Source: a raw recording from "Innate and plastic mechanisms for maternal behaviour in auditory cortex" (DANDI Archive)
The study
Virgin female mice can learn to retrieve isolated pups while co-housed with a mother and litter. The authors imaged calcium in excitatory or inhibitory auditory cortex neurons while playing tones, pup distress calls and altered calls, to ask how much of the sensitivity to calls is innate and how experience and oxytocin shape it.

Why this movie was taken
It is one of many recordings made to follow inhibitory neurons across co-housing (baseline, 24 h before first retrieval, first retrieval, 24 h after); retrieval was tested every 12 h. This is the session 24 h before. Pitch-shifted versions of one pup call were played; the session name suggests call 71b, listed as a prototype, shifted by 3, 6 and 9 semitones (our reading). Sound times are not stored, so no change can be tied to a sound. In vivo two-photon imaging, one grey panel; the indicator (type not recorded) brightens as calcium rises with firing. About 3.9 frames per s; the clip, 0 to 58.62 s, is an excerpt (raw frames 667-900 of 980). Running mean of 5 frames (1.3 s) and slight smoothing blur brief events; fine flicker is photon noise. No motion or bleaching correction; fixed contrast; scale and orientation unknown. The clip was not chosen for its content and may be uneventful.

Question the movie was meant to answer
Do inhibitory neurons change their calcium signal during a session of pitch-shifted pup calls at this stage of co-housing, and if so, which cells and how?

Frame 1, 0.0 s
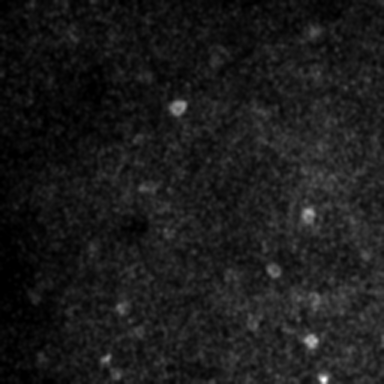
Inhibitory neurons of the auditory cortex are scattered thinly through this plane, as expected for GABAergic cells, which in mouse cortex make up only about a fifth or less of neurons. Excitatory cells should occupy much of the unlabelled tissue between them. Interneurons are driven by thalamic and local excitatory input; when they spike, calcium enters through voltage-gated channels and the indicator brightens, while the GABA they release limits and times the firing of their neighbours. In other work on maternal plasticity, pup experience and oxytocin shift this balance of excitation and inhibition, so the session probes how inhibition treats a pup call moved off its natural pitch, a day before this female first retrieves.

At the start, about half a dozen somata stand out and others are barely above the diffuse signal of neuropil and out-of-focus cells. Several, such as the isolated cell in the upper field and the mid-sized one in the close-up, are rings with dim centres, as when indicator fills the cytoplasm and is kept out of the nucleus, which suggests healthy cells. The more solid ones may be cut off-centre, express more indicator or hold more calcium. One frame cannot separate these, so brightness here is a baseline, not evidence of firing.

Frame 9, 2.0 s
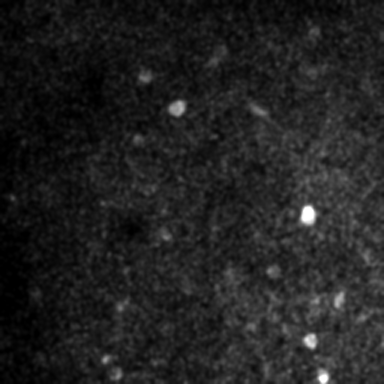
One inhibitory neuron on the right, the upper cell of the close-up, probably fires a sustained burst. Its soma climbs from a dim ring at the start to the top of the display range by 2.0 s. Because the rise outlasts the 1.3 s average, calcium probably built up over repeated spikes. It is the largest change but not the only one: the lower-right neuron below it brightens by about a quarter, the bottom-edge neuron by nearly half, and the diffuse signal from labelled processes and out-of-focus cells also gains about a quarter. These cells may share some of their excitatory drive.

Other changes are harder to assign to firing. A small elongated soma appears below the active cell from about 1.0 s, and a faint cell and a thin process, possibly a dendrite, emerge in the upper field. Meanwhile some faint somata fade and the isolated upper cell loses its dim centre. A slight depth shift could produce such mixed gains and losses and inflate the main cell's rise; its return to baseline in the same plane would favour calcium.

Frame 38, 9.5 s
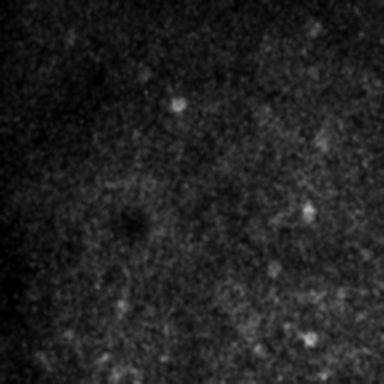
Inhibitory neurons and their processes probably take up calcium together for about a second near 4.1 s, and the mid-right neuron then ends its burst. The diffuse signal rises by about a quarter above an already raised level, fine neurites light up, and both subside by about 5 s. The lower-right neuron reaches the ceiling at this moment, and a small lower-left soma doubles in contrast, peaking a little later. Most somata keep their brightness, so activity in labelled dendrites and axons, driven by a shared input, explains the pulse better than a change of plane.

The mid-right soma stays near the display ceiling until about 6.5 s, so its true peak is hidden, then falls to its starting level by 9.2 s. A decline over several seconds fits firing that slows or stops while pumps and exchangers remove calcium and the indicator releases it. The bottom-edge neuron also falls, to under half its starting contrast by 7.2 s. Between 5.6 and 8.2 s the mid-sized ring and isolated upper neuron hold fairly steady, which favours calcium clearance. From about 8 s the tissue slides slightly sideways, so movement may exaggerate the last step.

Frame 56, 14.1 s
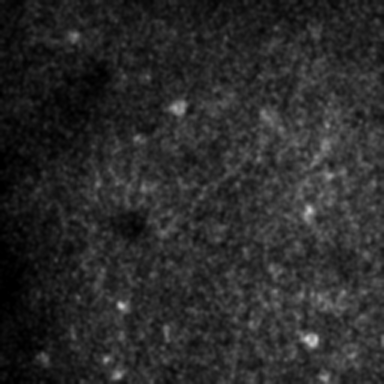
Inhibitory neurons show modest changes while the tissue is displaced, and a second brief field-wide rise then begins. From about 10 to 13 s the cells sit up to about a fifth of a soma width out of place. In this window an upper-right soma appears and holds until about 13.5 s, a soma emerges at the upper left, and a thin process with a bright end shows beside the mid-right neuron. These fit a changed plane. A small lower-left soma more than doubles to a peak near 11.8 s and falls by 13.3 s, as a short run of spikes would produce, but it does so within the displacement and is not secure.

At about 13.7 s, when the cells are almost back in place, the diffuse signal climbs across the whole field, reaching about a third above its earlier level by 14.1 s, and fine neurites light up. The mid-sized ring, lower-right and isolated upper somata brighten rather than fade. Calcium entering the dendrites and axons of many labelled neurons explains this best. The interval since the similar rise near 4 s is about 10 s, though a contribution from movement is not excluded.

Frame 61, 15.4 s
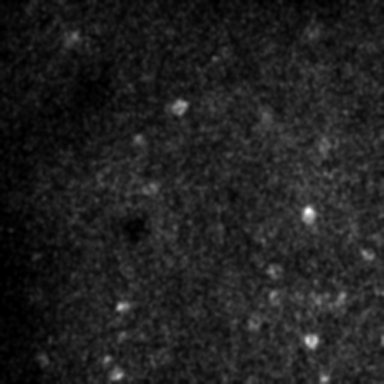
The inhibitory network's processes probably finish a brief shared response. The diffuse signal peaks near 14.3 s and is back near its resting level by 15.4 s, and the fine neurites fade with it. Dendrites and axons are themselves part of the neuropil, so their fading together fits one short calcium signal in many processes. The 1.3 s average blurs its edges, so the underlying event probably lasted only about a second. The small lower-left soma is modestly brighter than its surroundings through this time, and the cells hold nearly the same lateral position.

The mid-right neuron begins to rise as the shared signal ends. Its soma gains more than half its contrast between 14.1 and 15.4 s and fills out from an irregular patch to a solid oval, against a dimming background. Calcium entering during spiking would do this; a cut nearer the cell's middle could add to it. A soma near the right edge also begins to emerge by 15.4 s, while the lower-right neuron stays nearly steady. If the mid-right soma dims while its neighbours stay sharp, firing becomes more likely.

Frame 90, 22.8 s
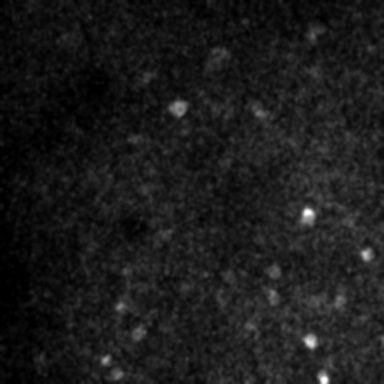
Several small inhibitory neurons become active in a staggered sequence, and the lower-right neuron then gives a larger response. The right-edge soma rises about five-fold to a peak at 16.6 s, together with a small soma to its lower left; the elongated soma and two lower-left somata peak at 17.4 to 17.9 s, and the lowest lower-left soma at 19.5 s. The diffuse signal, the mid-sized ring and the isolated upper neuron change far less, and the right-edge cell then dims over several seconds, starting well before neurites appear at 20 s. Firing followed by calcium clearance fits better than one shift of the plane, though a slow drift could help some cells emerge.

The lower-right neuron is a moderate ring until 18.4 s, rises to the ceiling at 20 to 21.5 s, then dims by 22.8 s. The bottom-edge neuron rises beside it, and the diffuse signal and fine neurites brighten with them near 21 s, so these cells may share input.

The mid-right neuron partly passes the earlier test: it peaks near 16.4 s and dims by 18.4 s while nearby somata stay sharp, then rises again to about 22.3 s. Two weaker bursts are plausible.

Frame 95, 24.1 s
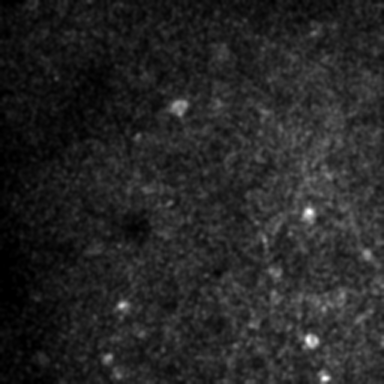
The inhibitory network's processes probably begin a third brief shared response, about 10 s after the last. From about 23.6 s the diffuse signal climbs, by nearly half at 24.1 s, and fine neurites light up beside and below the mid-right neuron. Many bright somata keep their own brightness against it, so part of their apparent fading is only lost contrast. The right-edge soma does lose signal, which could reflect calcium clearance after its peak near 22.8 s, suppression or a small movement.

Such regular spacing points to something that repeats in the session. A sound presentation is the obvious candidate, acting directly or through a movement it evokes, but the sound times are missing. Sounds can trigger small whole-body twitches in mice [PMC13326863].

The lower-right neuron holds steady instead of continuing its decline. The mid-right neuron dims before the diffuse rise, then holds. One small lower-left soma brightens with the shared signal at 24.1 s. It is the same cell that brightened near 4.4 s, which makes a repeated response to the shared input more likely.

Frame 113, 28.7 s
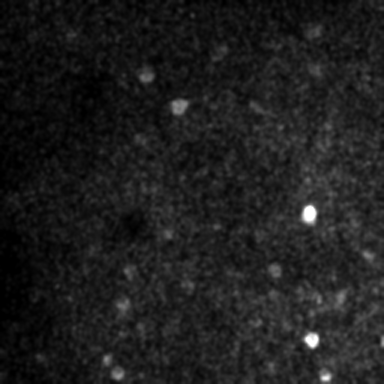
A lower-left inhibitory neuron probably fires with the shared network response, and the mid-right neuron then begins its strongest sustained burst since the opening one. The diffuse signal peaks near 24.6 s and is largely gone by 25.6 s. The lower-left soma rises about three-fold, peaks near 25.1 s and falls back by 26.5 s. Its peak and decline lag the diffuse signal by up to half a second, as expected if spikes load a soma with calcium that is then cleared; a shared change of plane would move both together.

The mid-right soma, in the same place as the cell of the opening burst, is bright only at one end at 24.8 s, fills by 26.4 s and stays at the display ceiling through 28.7 s. Spikes repeated over more than two seconds would keep calcium this high, though saturation hides the peak. The lower-right neuron also climbs to the ceiling, and a second, smaller diffuse rise appears near 27 s, so the two cells may share drive.

An upper-left soma emerges from about 26 s. The isolated upper neuron and the mid-sized ring change far less, so refocusing is unlikely to explain the main rise.

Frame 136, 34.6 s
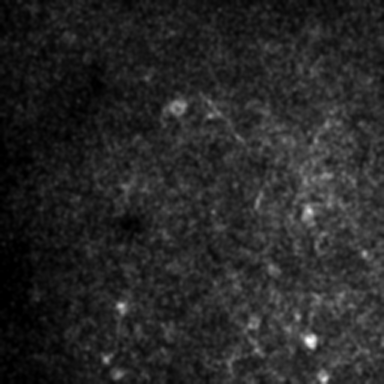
The mid-right inhibitory neuron probably stops or slows its firing and clears the calcium from its burst. Its soma falls from the display ceiling at 28.7 s to a dim patch by 32.5 s, with no long neurites crossing the tissue and the isolated upper neuron nearly steady. This resembles the decline after the opening burst and makes calcium a better explanation than a depth shift for most of the fall. The lower-right neuron loses over a third of its contrast in parallel.

Other interneurons follow their own time courses. The lowest lower-left soma peaks near 30.5 s and then dims, a neighbouring lower-left soma peaks at 30.0 and again at 32.3 s, and the right-edge neuron brightens to about 32.3 s and fades. These could be modest responses, with slow drift perhaps contributing as the upper-left soma fades.

By 34.6 s the diffuse signal has risen by more than half and fine neurites stand out, some beside the upper neuron. This is the fourth such pulse, again about 10 s after the last, and is probably a shared calcium signal in labelled processes. The mid-right cell's slight brightening since 33 s includes that signal and is not good evidence of renewed firing.

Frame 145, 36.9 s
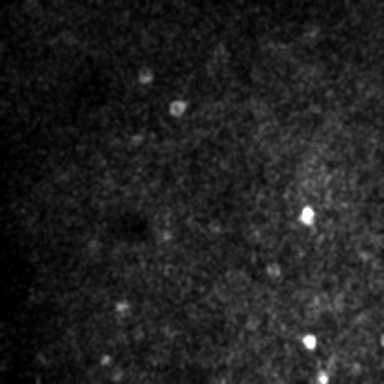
The mid-right inhibitory neuron probably begins another burst as the shared response subsides. Its soma is a dim patch until 35.3 s, brightens from one end by 35.8 s, and reaches the display ceiling across most of its area by 36.9 s, while a short process, probably a proximal dendrite, shows at its base. The lower-right neuron also climbs to the ceiling and the bottom-edge neuron gains about half, so at least three right-hand cells rise together, along with a second, smaller swell of diffuse signal near 36 s. Shared excitation is plausible.

The long neurites fade and the upper-left soma reappears, so a small change of plane may accompany these rises. It is unlikely to produce them alone, because the mid-right cell was dim at 32.5 s without those neurites. Its rises near 15 and 26 s also began as a diffuse pulse ended. Perhaps each pulse's trigger, such as a sound or the arousal and movement it evokes, recruits this cell late; arousal and locomotion do alter interneuron activity in auditory cortex [PMC10216262].

The lower-left neuron peaks with the pulse near 35.1 s and then dims, as after the previous one. The isolated upper neuron stays fairly steady.

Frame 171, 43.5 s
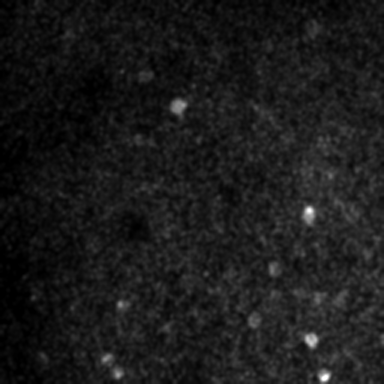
The mid-right inhibitory neuron probably stops or slows its firing soon after 36.9 s, so this burst is briefer than the previous one. Its soma leaves the display ceiling over most of its area by 37.9 s and dims until about 40.5 s, as expected while calcium is cleared. It then brightens slightly again at one end rather than sinking to the dim patch seen after its last burst, so weak continued firing or a changed cut through the cell is possible.

The lower-right neuron also falls from the ceiling by 37.9 s, then holds as a moderate ring. The two cells may have shared an input that ended, and the diffuse signal falls to rest with them. The isolated upper neuron fades little and later fills its centre.

The bottom-edge neuron rises on its own by about half between 39 and 42 s, a probable response, and the lowest lower-left soma brightens from 42.5 s, perhaps a smaller one. A ring-shaped soma beside the lower-right neuron also becomes distinct by 43.5 s, so drift in depth remains plausible.

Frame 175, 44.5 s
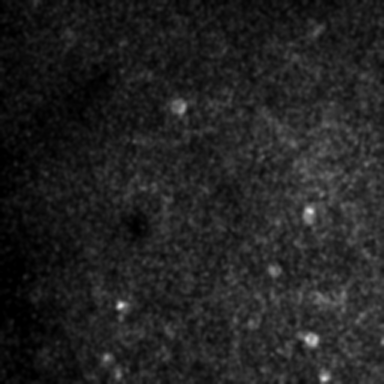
The inhibitory network's processes probably begin a fifth shared response, on schedule. The diffuse signal rises from about 44.0 s, gaining about a quarter by 44.5 s, and a faint neurite-like streak sharpens on the right. Earlier pulses came near 4, 14, 24 and 34 s, so the interval is steady at about 10.2 s. Spontaneous activity or restlessness rarely keeps such time; a stimulus on a fixed schedule does, so sound-evoked activity is the likeliest cause, either direct or through an evoked movement. Sound times are missing, so this remains an inference.

The small lower-left neuron doubles its contrast between 44.0 and 44.5 s, as it did in the previous two pulses, against neighbours that dim. A repeated response to the same trigger is now more likely than a chance recut of the cell.

The mid-right neuron dims modestly and shows no new burst. The bottom-edge neuron loses about a third of its contrast, and the upper-left and lowest lower-left somata fade. Calcium clearance, suppression or a small accompanying movement could each explain those losses.

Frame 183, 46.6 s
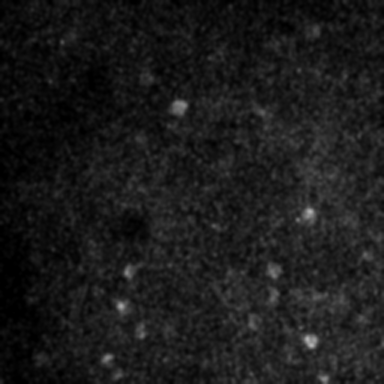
The inhibitory network's shared response ends, and the lower-left neuron again follows it. The diffuse signal peaks near 45.1 s, about half above rest, and is back to rest by 46.3 s. The lower-left soma peaks at 45.6 s, about three times its earlier contrast, and falls by a third or more by 46.3 s. The later peak and decline fit a short run of spikes followed by calcium clearance. A plane change that revealed both would not delay one of them.

The mid-right neuron dims a little further and shows no new burst. Its rises near 15, 26 and 36 s came as similar pulses ended, so this failure shows that the shared input does not reliably recruit it. Different sounds, or a different state of the animal, could explain why one pulse is followed by no burst, but neither is recorded here.

Several small somata become distinct in the lower left and lower right as the diffuse signal falls, and the bottom-edge neuron dims to a third of its level at 43.5 s. The first could be better contrast, a weak response or slight refocusing; the second fits clearance of its earlier calcium, perhaps helped by movement.

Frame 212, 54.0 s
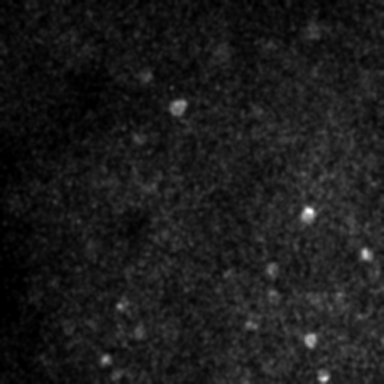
Two inhibitory neurons probably fire in turn. A second lower-left neuron, just above the lowest soma of that group and quiet until now, gives a sharp response: it jumps from moderate brightness to the display ceiling in about a second, peaking near 48.4 s, then dims until about 53 s. The diffuse signal and lower-right neuron change little during the jump, so a focus shift explains it poorly. A fast rise and slower fall fit a short run of spikes followed by calcium clearance. A small soma at the top of the group brightens from 46 s, peaks with it near 48 s and fades by 50.2 s, perhaps a weaker shared response.

The mid-right neuron then probably begins another burst, going from a diffuse patch at 50.2 s to the ceiling at 51.5 and 52.7 s, and dimming partly by 54.0 s. A modest diffuse rise with short neurite-like streaks accompanies it near 51.2 s. This falls between the 10 s pulses, so the cell can also fire without them.

The lower-right neuron meanwhile declines, which argues against a common surge. The right-edge soma brightens to a peak by 54.0 s, which fits firing.

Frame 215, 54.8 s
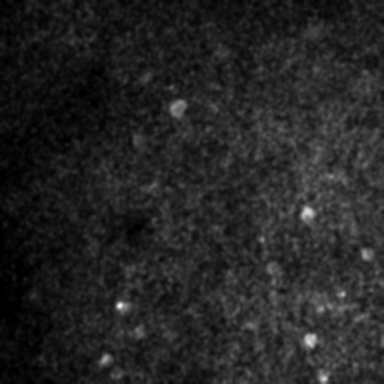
The inhibitory network's processes probably begin a sixth shared response, in the series near 4, 14, 24, 34 and 45 s. The diffuse signal rises from 54.3 s and is about 40% above rest by 54.8 s, while fine streaks and spots light up on the right. The isolated upper neuron dims only slightly against it. The pulse is again on schedule, so a regularly presented sound, or a movement it evokes, is the most likely trigger, and calcium in labelled dendrites and axons is the most likely signal.

The responsive lower-left neuron doubles its contrast between 54.3 and 54.8 s, reaching the ceiling in one small spot. It has now risen with the pulses near 4, 24, 35, 45 and 54 s, and weakly with that at 14 s, which makes firing on this cycle more likely than repeated recutting.

The right-edge soma falls by a third, as it also did at the 24 and 34 s pulses. It could be suppressed, clearing calcium or moving slightly out of focus. The mid-right neuron keeps dimming and gains a darker notch, which fits calcium clearance plus a changed cut.

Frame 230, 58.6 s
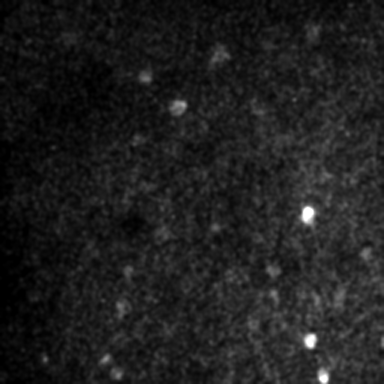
The lower-left inhibitory neuron gives its largest response, and the mid-right neuron then probably begins another sustained burst as the sixth shared pulse ends. The diffuse signal peaks near 55.3 s and subsides by 56.6 s. The lower-left soma rises about four-fold, peaks near 55.8 s, half a second after the diffuse signal, and is back near rest by 58 s. It has now brightened with every pulse, so firing locked to the common trigger is the best explanation.

The mid-right soma dims slightly through the pulse, brightens from one end by 56.8 s and fills to the display ceiling by 58.6 s, while the isolated upper neuron changes little. This favours calcium building up over repeated spikes. Its rises followed the pulses near 14, 24, 34 and 55 s but not 45 s, and the 4 s pulse fell within a saturated burst. Since it also fired between pulses, a loose link to the trigger is possible but not shown. The clip ends before any clearance.

The lower-right neuron brightens by more than half from 54.8 s, starting during the pulse, and the bottom-edge neuron nearly doubles from 56.5 s. Several right-hand cells may therefore share this drive.

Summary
Auditory cortex inhibitory neurons receive thalamic and local excitation. Spiking admits calcium, which brightens the indicator, and the GABA they release restrains and times neighbouring cells. Two kinds of activity appear here. First, the diffuse signal from labelled processes rises across the field for about a second at 4.1, 14.3, 24.6, 34.8, 45.1 and 55.3 s, by about a quarter to two thirds, with fine neurites lighting up. Somata mostly keep their brightness, so shared calcium entry into dendrites and axons is likelier than a shift of focus. One lower-left neuron brightens with every pulse, weakly at 14 s, and usually peaks a few tenths of a second later. Second, individual neurons fire on their own timing. The mid-right neuron probably burst at about 1 to 7, 26 to 29 and 51 to 53 s, briefly near 37 s, and again from 57 s, with weaker rises near 16 and 22 s. The lower-right neuron rose near 4, 20 to 21, 28, 37 and 56 s, several small neurons at 16 to 20 s, and a second lower-left neuron at 48 s. Tissue was clearly displaced near 10 to 13 s, and small movements may colour other changes.

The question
Yes, inhibitory neurons probably do change calcium during this part of the session. The mid-right cell changes most: it is a ring at 0.0 s, reaches the display ceiling by 2.0 s, returns near baseline at 9.5 s, fills again at 28.7 s and falls to a dim patch by 32.5 s. The lower-left cell is the best candidate for a sound response, because it follows the regular pulses (25.1, 45.6 and 55.8 s are clearest). Many smaller changes remain uncertain, and saturation hides peak sizes. Without sound times or matched sessions, the movie cannot show which call version drove what, pitch tuning or any effect of co-housing.

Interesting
1. The pulses recur every 10.2 s, which equals 40 raw frames. In another mouse's recording from this set, the two strong pulses fall at the same point of a 40-frame cycle while somata stay in focus. I am fairly confident they follow the trial schedule, and so probably the calls. They could be direct sound responses or activity linked to sound-evoked body movement, which explains much sound-evoked activity in visual cortex [PMC9905016]. Sound logs and video of the animal would separate these.

2. The lower-left neuron follows the pulses closely, and its lag and slower decline favour firing over recutting. The size varies from pulse to pulse, perhaps with the pitch shift or with arousal. My confidence in locking is fairly high and in any tuning none. Many repeats sorted by call version would test it.

3. The mid-right neuron rose after four pulses but not after 45 s, and also between pulses, so its link to the trigger is unproven. Motion-corrected traces aligned to pupil size, locomotion and sounds, with interneuron subtype labelling and a calcium-insensitive second fluorophore, would help.

